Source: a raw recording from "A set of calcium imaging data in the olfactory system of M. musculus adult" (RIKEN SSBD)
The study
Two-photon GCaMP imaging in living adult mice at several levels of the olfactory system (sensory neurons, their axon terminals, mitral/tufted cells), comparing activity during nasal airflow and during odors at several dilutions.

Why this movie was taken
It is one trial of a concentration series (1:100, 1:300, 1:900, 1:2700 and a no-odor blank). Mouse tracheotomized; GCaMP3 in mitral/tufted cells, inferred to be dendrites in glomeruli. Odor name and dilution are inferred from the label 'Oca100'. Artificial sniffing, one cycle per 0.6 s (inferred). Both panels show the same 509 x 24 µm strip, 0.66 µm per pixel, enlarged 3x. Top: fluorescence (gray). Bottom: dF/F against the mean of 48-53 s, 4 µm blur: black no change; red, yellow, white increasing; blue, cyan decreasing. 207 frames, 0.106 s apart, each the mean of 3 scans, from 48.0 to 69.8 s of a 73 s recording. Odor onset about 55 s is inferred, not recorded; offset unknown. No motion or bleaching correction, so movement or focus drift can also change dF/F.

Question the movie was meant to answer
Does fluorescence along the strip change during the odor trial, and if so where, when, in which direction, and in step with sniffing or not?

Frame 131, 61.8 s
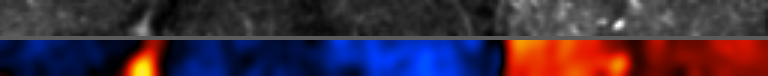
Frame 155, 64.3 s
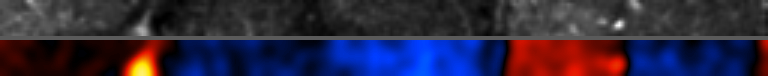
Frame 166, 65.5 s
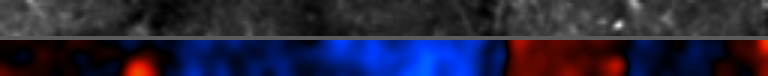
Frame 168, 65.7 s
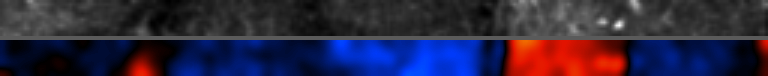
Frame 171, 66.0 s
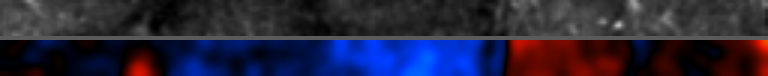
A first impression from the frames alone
After the strong odor response, sniff-locked pulses seem to jump between two phases half a cycle apart, first in the second glomerulus, later in the first. Seen: the second glomerulus makes only a shoulder at its old phase (61.2 s), then peaks at 61.5-61.6 s and stays about half a sniff later than before. The first ripples near its old phase (66.1, 66.6, 67.2 s), flattens near 67.7 s, then rises with its neighbour at 68.1 s. The opposite end keeps close to its original timing, so the airflow itself did not shift. Inference: a shoulder or a flat cycle at the moment of change fits two fixed drives per sniff, such as inflow and outflow, whose relative weights change, better than one slowly lengthening delay. Residual odor washed out by each clean sniff could also invert the phase, although the fast-rise, slow-fall pulse shape argues for real bursts. The earlier notes report the second glomerulus's shift at 1:300 and 1:900 but not without odor. A change of sniff phase that outlasts the odor is not explained by the background.

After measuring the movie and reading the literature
Sniff rhythm shifts after strong odor ends
In one mouse, two neighboring odor-processing spots in the brain kept pulsing with each artificial sniff after a strong smell ended, but about 0.4 of a sniff cycle away from their earlier timing, while a distant spot in the same image kept its original timing.

The cause cannot be tested with these files: there is no airflow, odor or sensory-input record. The test of jump against slide was run and did not decide. What follows rests on one mouse and one trial per condition.

Before odor, the strip pulses once per artificial sniff, at 1.672 Hz. At 1:100 two adjoining glomeruli respond strongly from about 55 s. When the response drops at about 61 s, which I take as odor offset, the second glomerulus (G2) moves from -53 ms to +208 ms against its pre-odor phase within two cycles and stays there. The first (G1) falls below baseline, pulses near its old phase, then advances to about -260 ms by 69 s, with a flat cycle near 67.7 s. The opposite end stays within about 40 ms after 62 s.

Counts: after 62 s, G2 is shifted in 12 of 12 windows at each of 1:100, 1:300 and 1:900, in 1 of 8 usable windows at 1:2700, and in none of the blank. G1 is shifted only at the end of 1:100 and 1:300 (2 of 7 and 2 of 9 usable windows), and in none at 1:900, 1:2700 or blank. The windows overlap. Averaging three scans, the decaying baseline, saturation and light spread do not produce it. The excerpt ends before any recovery.

The reader's mechanism, two fixed drives whose weights change, is possible but not shown. Both models fit G1 about equally and energy at twice the sniff rate is uninformative. Against fixed phases, G2's late phase drifts at 1:900 and it slides through intermediate phases during odor at 1:300 and 1:900.

Every shifted window comes with fluorescence above baseline, but raised fluorescence is not enough: the blank has 8 raised, unshifted G2 windows, and G1 at 1:2700 has one. Late G2 pulses at 1:100 rise faster than they fall, as bursts would, though at 1:900 just after odor they do not. I infer that lingering odor or recovery from adaptation drives the shifted pulses while the inhalation drive is weakened. Washout of a tonic response, or a changed balance of tufted and mitral dendrites, remains open.

The nearest papers opened report odor-driven phase change in these cells (PMC7378796) and post-odor inversion of which glomeruli are active (PMC13066794). What remains new is a timing shift that outlasts the odor, in some glomeruli only. The probable source paper, which concerns sniff phase, could not be read and may already show it.

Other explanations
1. Washout of a tonic residual response by each clean sniff (about 0.2). For: shifts occur with raised fluorescence. Against: at 1:100 G2 troughs reach 1.01 x baseline, pulses stay 28-30% of the mean as it falls from 1.96 to 1.17, and they rise faster than they fall. At 1:900 just after offset (62-64.5 s) the rise takes 0.55 of the cycle, which does not show a burst shape. Not excluded.

2. Changed balance of tufted and mitral dendrites in one glomerulus, or sniff-timed inhibition with rebound (about 0.25). For: the two types lock differently to sniffing (PMC7378796), and inhibition shifts mitral-cell phase in a model (PMC5179112). Neither separated nor tested here.

3. Changed airflow or valve timing for the whole nose: below 0.05, since L keeps its phase after 62 s while G2 does not. A local change of flow inside the nose is not excluded.

4. Motion, focus, bleaching, scatter, display scaling or processing: below 0.03. Borders are sharp and the blank is steady. Averaging 3 scans keeps 95% of the sniff signal and 81% of its double, with Nyquist 4.7 Hz, and unshifted pulses simulated on a decaying baseline return within 25 ms. The excerpt ends at 69.8 s of 73 s, so recovery is not seen.

5. Indicator saturation can weaken pulses at the odor plateau but cannot shift them near baseline.

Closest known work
Nearest opened papers (passages around search words, not whole papers):
PMC7378796, nearest on phase: mitral and tufted cells lock differently to sniffing, and odor advances mitral phase. Same: sniff phase in the same cell classes changes with odor. Differs: passages read concern the odor period.
PMC13066794, nearest on aftereffect: inverted OFF responses outlast odor in mouse glomerular dendrites. Differs: the inversion is in which glomeruli are active, not sniff timing.
PMC5179112: respiration-linked inhibition shifts mitral phase (recordings and model). Differs: optical stimulation, no post-odor state.
Left as new: a shift of about 0.4 cycle that outlasts the odor in some glomeruli and not others.
Also opened, no post-odor phase shift found: PMC8059884, PMC5719977, PMC6597857, PMC8578712, PMC3610170, PMC9008203.
Not opened: PMC4585128 (glomerular habituation), PMC3626767 (retronasal maps). Patterson 2013 PNAS odor afterimage: seen only as a citation.

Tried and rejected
Saturation and repeated frames: none significant. Change of sniff rate: none in blank or reference. Light spread from G2: rejected by its dark other neighbor. Averaging and decaying baseline as a cause: rejected by simulation. Two phases against slide: undecided (the first attempt, a check, failed on a code error). Doubled-frequency energy: inconclusive. 'Raised fluorescence explains the shift': not sufficient. Spatial mixing within G1 during the transition: scattered, with a weak hint that the part near G2 shifts first at 1:300; not claimed. The claim of a shift at 1:900 holds for G2, not for G1.

